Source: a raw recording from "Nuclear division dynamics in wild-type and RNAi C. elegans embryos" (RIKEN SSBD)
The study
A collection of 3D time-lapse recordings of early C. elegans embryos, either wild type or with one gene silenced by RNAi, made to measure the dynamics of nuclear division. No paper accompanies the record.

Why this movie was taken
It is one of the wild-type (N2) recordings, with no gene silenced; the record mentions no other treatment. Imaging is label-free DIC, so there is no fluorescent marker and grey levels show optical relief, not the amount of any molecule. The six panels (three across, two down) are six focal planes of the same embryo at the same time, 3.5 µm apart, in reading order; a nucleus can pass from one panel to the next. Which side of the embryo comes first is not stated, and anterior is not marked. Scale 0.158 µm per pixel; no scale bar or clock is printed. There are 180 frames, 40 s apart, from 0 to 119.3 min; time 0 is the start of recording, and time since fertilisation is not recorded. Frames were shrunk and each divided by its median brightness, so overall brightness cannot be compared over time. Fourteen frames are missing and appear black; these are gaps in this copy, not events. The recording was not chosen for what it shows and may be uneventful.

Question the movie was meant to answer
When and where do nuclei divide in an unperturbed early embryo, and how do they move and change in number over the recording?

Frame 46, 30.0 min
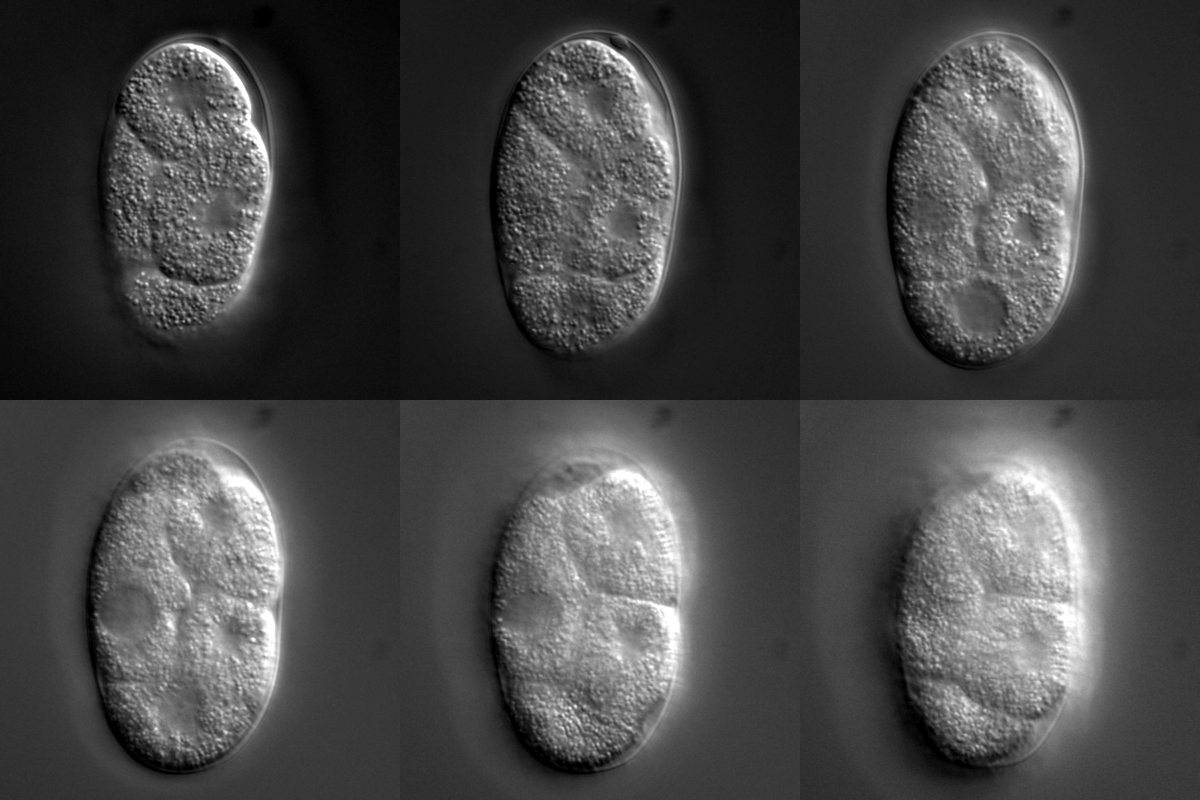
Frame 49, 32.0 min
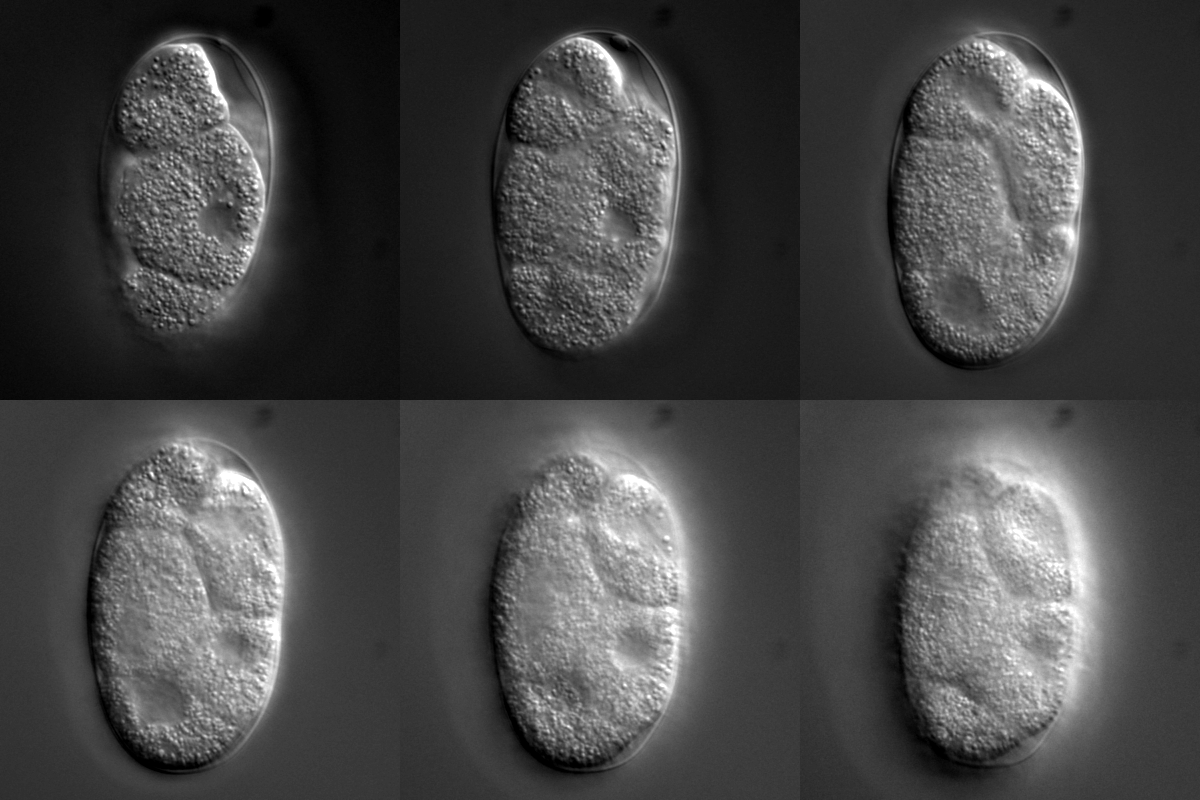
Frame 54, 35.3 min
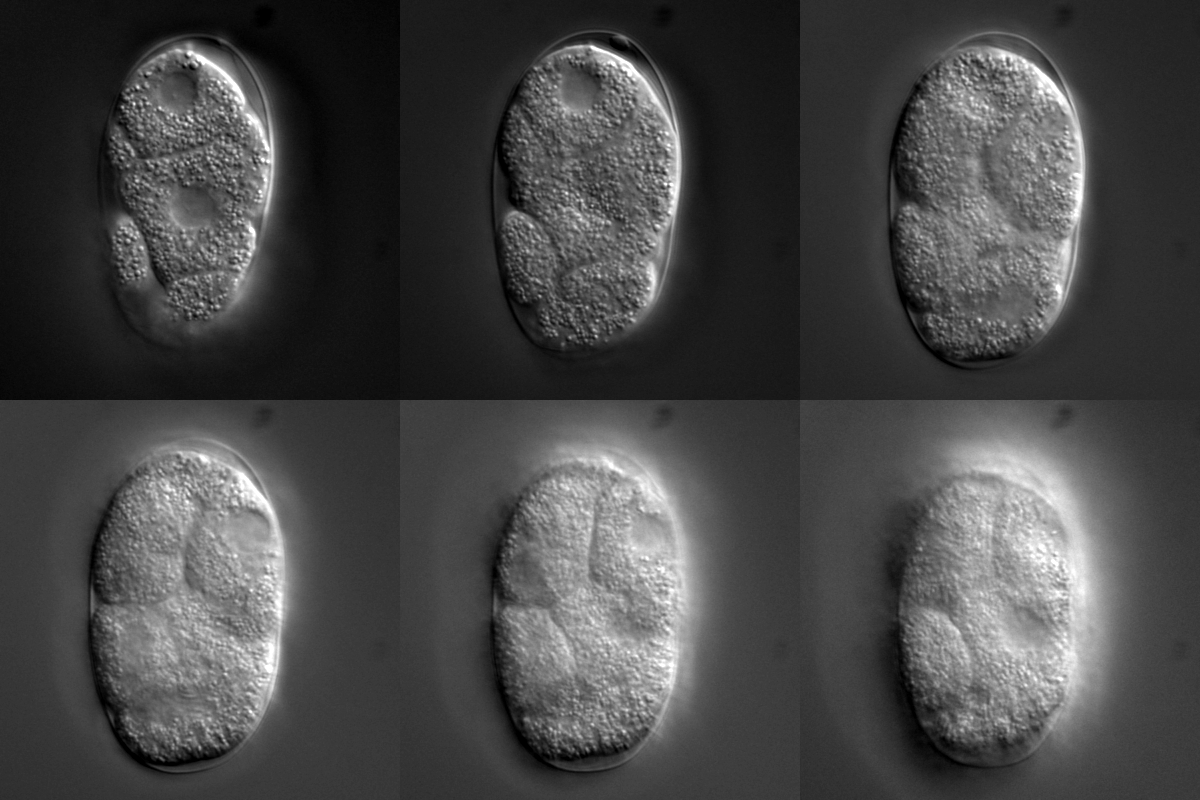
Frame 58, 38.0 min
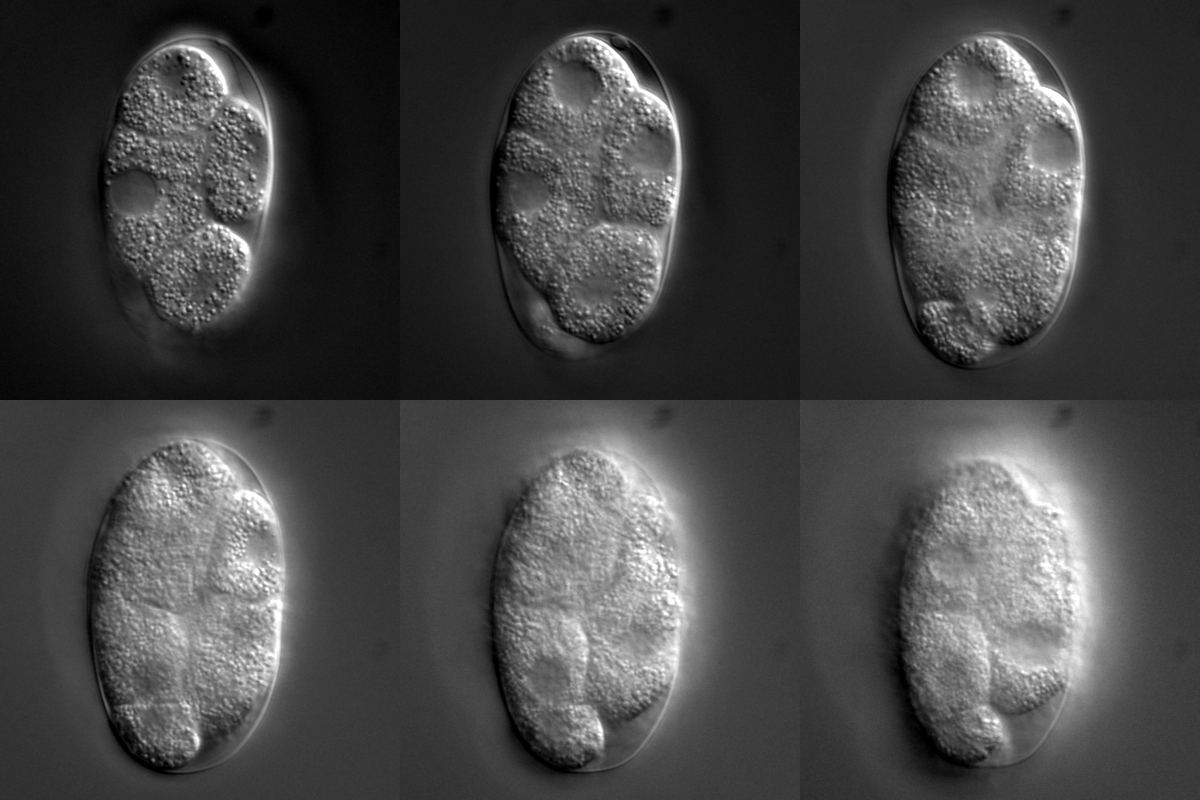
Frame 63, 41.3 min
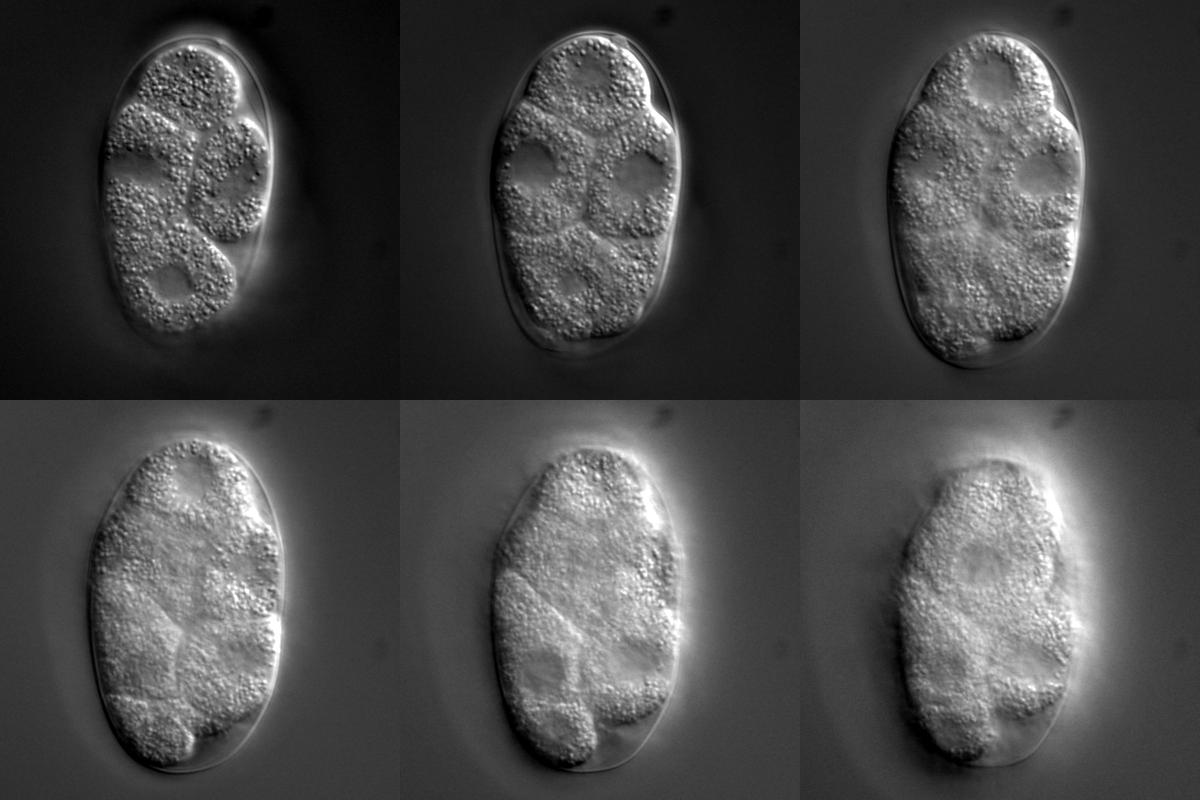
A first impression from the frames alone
The whole-embryo roll may begin during EMS cytokinesis, earlier than the notes state. In the nearest plane ABpl's nucleus lies toward the dorsal edge at 32.0-34.0 min, near the middle at 35.3, toward the former ventral edge at 37.3-38.0 and close to it at 41.3. This looks like one continuous sweep. Note 10 read its first half as microtubule-based centring, but a nucleus that is centring should stop at the cell centre, and this one continues past the midline as deep cells rise. The roll could therefore start while EMS is cleaving (furrow from 33.3 min) and before P2 divides. Rotation about the long axis is known in mounted embryos. Its onset relative to EMS and P2 division bears on the cause: chiral flow in AB cells, force from EMS cytokinesis, or packing of seven to eight cells in a flattened shell.

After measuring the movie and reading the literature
Early worm embryo's known roll does not start early
A cell nucleus seems to sweep smoothly across the young worm embryo, but for the first two minutes only the nucleus moves inside a still cell; the embryo itself rolls later, in a movement that is already known.

What speaks against a simple story comes first. Of four wild-type embryos, one shows no sustained roll, one shears mainly in its near half and first turns the other way, and one has slow anterior turning before its main roll. A rigid fit of all nuclei was not possible, and no cause was tested.

In the main movie anterior is up, dorsal right, and, from the order of divisions, the left side faces the first plane. The ABpl nucleus does cross that plane, about 95 pixels (15 µm) between frames 48 and 61. The first reader took this as one continuous roll starting while EMS cleaves.

It has two phases. From 32.0 to 34.0 min the nucleus moves 9 pixels while the granules around it do not follow and the body edges shift by no more than 6 pixels. A roll must push near and far planes in opposite directions. That shear is +0.7, -3.0 and -0.9 degrees per frame in this window, and the method returns imposed shears of 3 to 10 degrees to within 0.3. ABar, which should rise if the embryo were rolling, stays in planes 4-5 until 35.3 min and then climbs to plane 2 by 38.0 min. So both of the reader's refutation tests go against an onset at 32-34 min. By 35.3 min the edges have moved, so the first test holds only to 34.0 min.

ABpl begins to move ventrally between 34.0 and 36.0 min, near half first; the whole embryo turns from 36.0 min at up to 10 degrees per frame, 36 degrees in all. By eye, EMS furrows at frames 50-51 and P2 cleaves at 54-55. Frame 53 is missing, so a start in late EMS cytokinesis remains possible.

Late shear occurs in 2 of 3 other wild-type movies, about 53 and 20 degrees; only the first turns clearly in both halves. In all three embryos with late shear the inferred direction is left side ventral, but axes are inferred and n is 3. Timing at P2 cleavage fits two embryos and not the third, so I drop that link.

The movement is known. PMC6776615 reports invariant chiral rearrangement, with ABpl moving ventrally 300-400 s after ABp cytokinesis under the influence of EMS cytokinesis. PMC8794267 names ABpl migration and global rotation at the eight-cell stage. PMC7394549 reports chiral flows that fit the earlier bout. The record is silent.

The early-onset claim is not supported in this embryo; what is left as new is small.

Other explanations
1. One continuous roll from 32 min (first reader): against, shear +0.7, -3.0, -0.9 deg at f49-52 and ABar not rising; the shear method recovers an imposed 3 deg. For: slow anterior turning across EMS cleavage in wt_N2_030207_02, and the gap at frame 53. Likelihood 0.08 as stated; 0.2 for a start in late EMS cytokinesis.
2. Nuclear movement within ABpl only: against, far planes move +7 to +10 px the opposite way at f55-57 and ABar rises three planes. Likelihood 0.02.
3. Passive turning of a flattened embryo: compatible. In three embryos with late shear the inferred direction is left side ventral, one seen apparently from the right, which favours an intrinsic hand; but n=3, axes are inferred and a fourth does not roll. Not tested.
4. Net-rotating cortical flow in P2: PMC7394549 reports net-rotating flow in P/EMS divisions. Cortex not imaged; not testable. Against: in wt_N2_030213_02 shear starts at f56-57, apparently before P2 cleaves (about f58-60 by eye).
5. ABpl migration with neighbours displaced, rather than rigid rotation: fits the near-first onset in the main movie and near-only shear in wt_N2_030213_02. A rigid-body fit was not made. Likelihood 0.4 as part of the cause.
6. Stage drift or focus: against, opposite motion in different planes within a fixed shell. Below 0.02.

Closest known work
Nearest, opened in passages: PMC6776615. It describes chiral morphogenesis as a rotational rearrangement with invariant direction and times ABpl after ABp cytokinesis: myosin accumulation 0-300 s, ventral movement 300-400 s (influenced by EMS cytokinesis), dissipation during P2 division 400-500 s. Same: a pause, then ventral ABpl movement around the EMS and P2 divisions. Differs: fluorescent cortex of ABpl, no DIC roll rate. PMC8794267, opened in passages: long-range ABpl migration and global rotation at the 8-cell stage, embryos compressed. Same: roll and stage. Differs: model and fluorescence; the passages read give no onset relative to P2. PMC7394549, opened in passages: chiral flows and skews of about 24-28 deg in ABa/ABp, which fit the first bout. PMC4269833: abstract only. Pohl and Bao 2010 is known only through these papers. Left as new: at most a DIC roll-rate curve for one embryo.

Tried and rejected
Against my reading or failed: axis fit failed for wt_N2_030224_04 and was redone by hand: about -7 deg f52-56, +12 deg f59-66, no sustained roll. wt_N2_030213_02 turns -11 deg the opposite way at f52-55, around EMS cleavage, before about +20 deg; its far half hardly shears at f58-60. wt_N2_030207_02 has a reversed bout of +18 deg at f67-69, after the roll, and slow anterior turning before it. Plane medians mix cell division with rotation, so the first bout is not a clean roll. The weighted depth average for ABar is contaminated by smooth background in planes 1 and 6, so the sharpest plane and the images were used. E and P3 depth were not tracked. A rigid 3D fit of all nuclei, asked for by the first reader, was not done: too few nuclei are visible throughout. RNAi movies unscored. Artefact check: measurements use single planes and raw consecutive frames, not projections; block medians average over cells, and per-frame median scaling cannot create opposite motion in different planes. The missing frame 53 does blur onset.

